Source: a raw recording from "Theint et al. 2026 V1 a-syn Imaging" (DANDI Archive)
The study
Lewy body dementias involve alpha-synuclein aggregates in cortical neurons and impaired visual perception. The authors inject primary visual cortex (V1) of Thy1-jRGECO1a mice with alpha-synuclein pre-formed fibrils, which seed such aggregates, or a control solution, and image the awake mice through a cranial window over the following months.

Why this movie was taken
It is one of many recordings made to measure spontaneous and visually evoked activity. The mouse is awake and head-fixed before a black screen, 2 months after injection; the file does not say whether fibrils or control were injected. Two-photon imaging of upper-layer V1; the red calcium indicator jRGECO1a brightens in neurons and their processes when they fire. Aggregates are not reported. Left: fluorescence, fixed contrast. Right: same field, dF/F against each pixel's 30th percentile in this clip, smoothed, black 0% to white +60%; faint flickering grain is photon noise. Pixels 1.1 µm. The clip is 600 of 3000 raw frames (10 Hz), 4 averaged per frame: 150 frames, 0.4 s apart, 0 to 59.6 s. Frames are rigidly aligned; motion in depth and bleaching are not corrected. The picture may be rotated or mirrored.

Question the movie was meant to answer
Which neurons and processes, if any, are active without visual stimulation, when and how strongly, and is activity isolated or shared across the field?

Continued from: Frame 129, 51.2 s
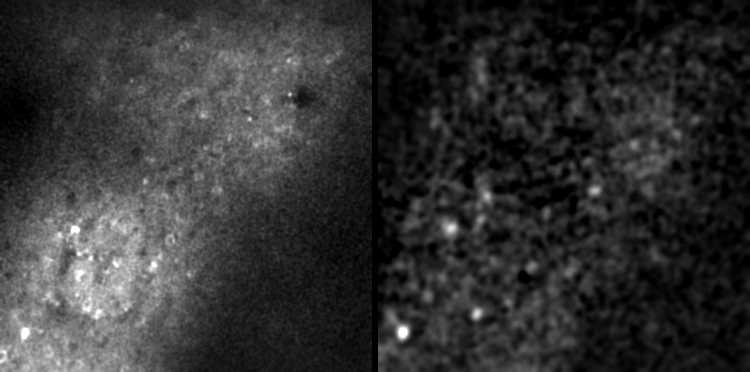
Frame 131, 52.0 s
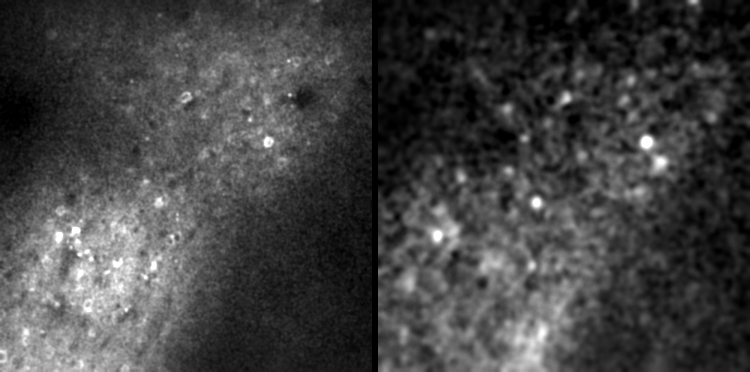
Many cells fire together, in the largest shared moment so far: about a dozen compact sites are active at once. The strongest is the neuron near the dark gap that fired alone at 0.4 s and again at 2.0-2.4, 12.0 and 42.4 s. Its ring was weakly raised at 51.6 s and now passes the +60% ceiling, so a burst is likely. Its neighbour, also active at 20.4 s and already raised at 51.6 s, strengthens in place. A soma nearer mid-field and a bright-region site reach the ceiling, and the upper-field ring active at 49.6 s brightens modestly. Resting rings and spots are sharp across the field, which argues against a new depth shift as the cause.

The lower-corner site, at about its peak at 51.2-51.6 s, is now falling, as clearance predicts. The second lower site holds through 51.6 s and has gone.

Neuropil rises broadly, about 20% above its usual level in the bright region and 9% in the upper field. Such an uneven rise with so many somata fits shared recurrent, thalamic or arousal-linked input. A 0.4 s frame cannot show that spikes were synchronous.

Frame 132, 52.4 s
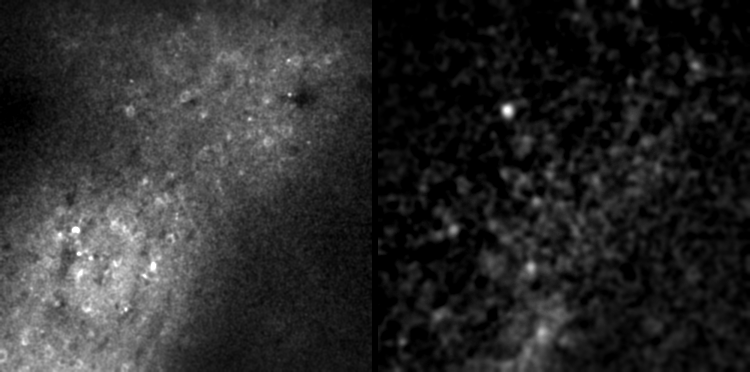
The shared activity of 52.0 s ends within one frame, and a different upper-field neuron fires. The soma near the dark gap drops from above the +60% ceiling to near baseline in 0.4 s, with its resting ring still faintly visible. Its neighbour, the mid-field soma and the bright-region site fall just as abruptly. Once spiking stops, this indicator loses half its signal in about 0.11-0.18 s [PMC6181368], so clearance alone can explain such a fall. The other resting rings and spots keep their contrast, which makes a depth shift unnecessary. A shared end is what a brief volley of common input would leave.

The upper-field soma now above the ceiling lies in the dimmer tissue away from the dark gap and was weakly raised at 52.0 s. It fired alone several times before, at 3.2, 10.8 and 14.4 s among others, so another burst is likely. It rises while its surroundings dim, which broad gain cannot explain.

Neuropil falls to about its usual level overall, staying modestly raised in the lower bright region, as expected when shared input subsides.

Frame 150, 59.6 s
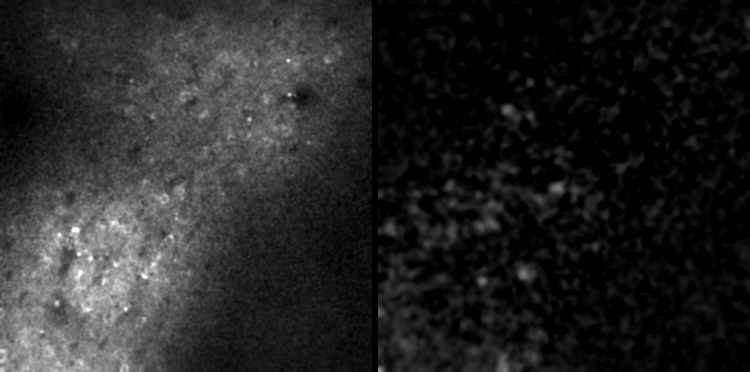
After the shared event the network returns to sparse firing by cells seen before. The soma in the dimmer upper tissue is nearly at baseline by 53.6 s, exceeds the +60% ceiling at 55.2 s, falls to about half by 55.6 s and exceeds it again at 56.0 s, all in the same place. Two bursts about 0.8 s apart are the simplest reading. Several lower bright-region sites fire at 55.2-55.6 s. A lower bright-region ring, which flashed at 1.6 s, flares at 58.4 s and is gone a frame later, and the upper edge soma bursts at 58.8 s.

A compact site at the bright region's edge stays raised from 53.6 to 58.4 s, strongest around 57.2 s, and is now weaker. That outlasts a single transient, so renewed firing is possible; however, it matches a solid bright spot, so a lasting focus change could also raise it.

Neuropil drops at 52.8-54.0 s and stays mostly at or below its usual level. At 53.6 s it is about 11% down in the bright region but only 3% in the lower flank, too uneven for a simple optical loss, so weaker shared input is likely. Overall, the clip supports sparse, staggered spontaneous activity with occasional shared moments; disease effects cannot be judged.

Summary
In awake V1, excitatory neurons fire without a visual stimulus, driven by recurrent, thalamic and arousal-related input. Spiking opens voltage-gated calcium channels, jRGECO1a brightens, and the signal falls as calcium is cleared; in Thy1 mice it halves in about 0.11-0.18 s [PMC6181368], so bursts often vanish within one 0.4 s frame. In this clip small, changing sets of cells fired in staggered bursts, many of them repeatedly. The neuron near the dark gap fired at 0.4, 2.0-2.4, 12.0, 42.4 and 52.0 s. A soma in the dimmer upper tissue reached the ceiling at 3.2, 10.8, 14.4, 52.4, 55.2 and 56.0 s. A mid-field site fired at 4.0-4.8, 12.4-13.6 and 17.2 s. A bright-region-edge soma fired at 17.6, 22.8, 36.8 and 58.8 s, and upper-field cells at 26.0-28.0 s. Neuropil rose and fell across the field, most strongly up at 50.8 and 52.0 s and down at 22.4, 25.6 and 34.4 s. Depth movement is clearly supported only around 50.8 s. Activity was sparse again at the end.

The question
The movie answers much of it. Firing is best supported where a cell body brightens and fades in place: the gap neuron at 0.4 and 42.4 s, the cell below the gap at 29.6-30.4 s, and the two edge somata at 36.8 s. Several events exceeded +60%, but display clipping hides their peaks. Activity was mostly isolated: on average two to three compact sites were active per frame. Sharing was superimposed on this: 13 sites were active at 52.0 s and about ten at 3.6 s, and high-neuropil frames held about five active sites against fewer than one in low-neuropil frames. This link exceeds chance and remains without the 49.6-52.4 s period. When neuropil dimmed by about 10%, resting rings and spots lost only about 4% of their contrast, so simple loss of light does not explain the swings. Shared neuropil calcium is likelier, as known for mouse V1 [PMC5519560], though movement without firing is not excluded. Spike synchrony cannot be shown at 0.4 s. Processes are less certain: thin lines at 3.6 s were probably dendrites. Disease effects cannot be judged.

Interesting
1. A few cells fired again and again, while many visible rings never clearly brightened. Repeated activity is well supported; whether these cells dominate beyond this minute is uncertain. Test by tracking segmented somata in all 3000 frames and comparing event rates across sessions.

2. Some neighbours fired together more than once. Two adjacent upper-field sites overlapped at 27.2 and 36.4 s, but their order reversed, so one does not simply drive the other. Three neighbouring edge sites rose together at 20.8 and 47.2 s. Shared input is a plausible cause, with low to moderate confidence. Test with faster multi-plane imaging and targeted single-cell stimulation.

3. Neuropil and the number of active cells rose together. Arousal might raise cortical input across the field, and at 50.8 s movement probably coincided with it. Moderate confidence in a neural contribution, low in arousal as the cause. Test with running and pupil records, plus a calcium-insensitive reference fluorophore.

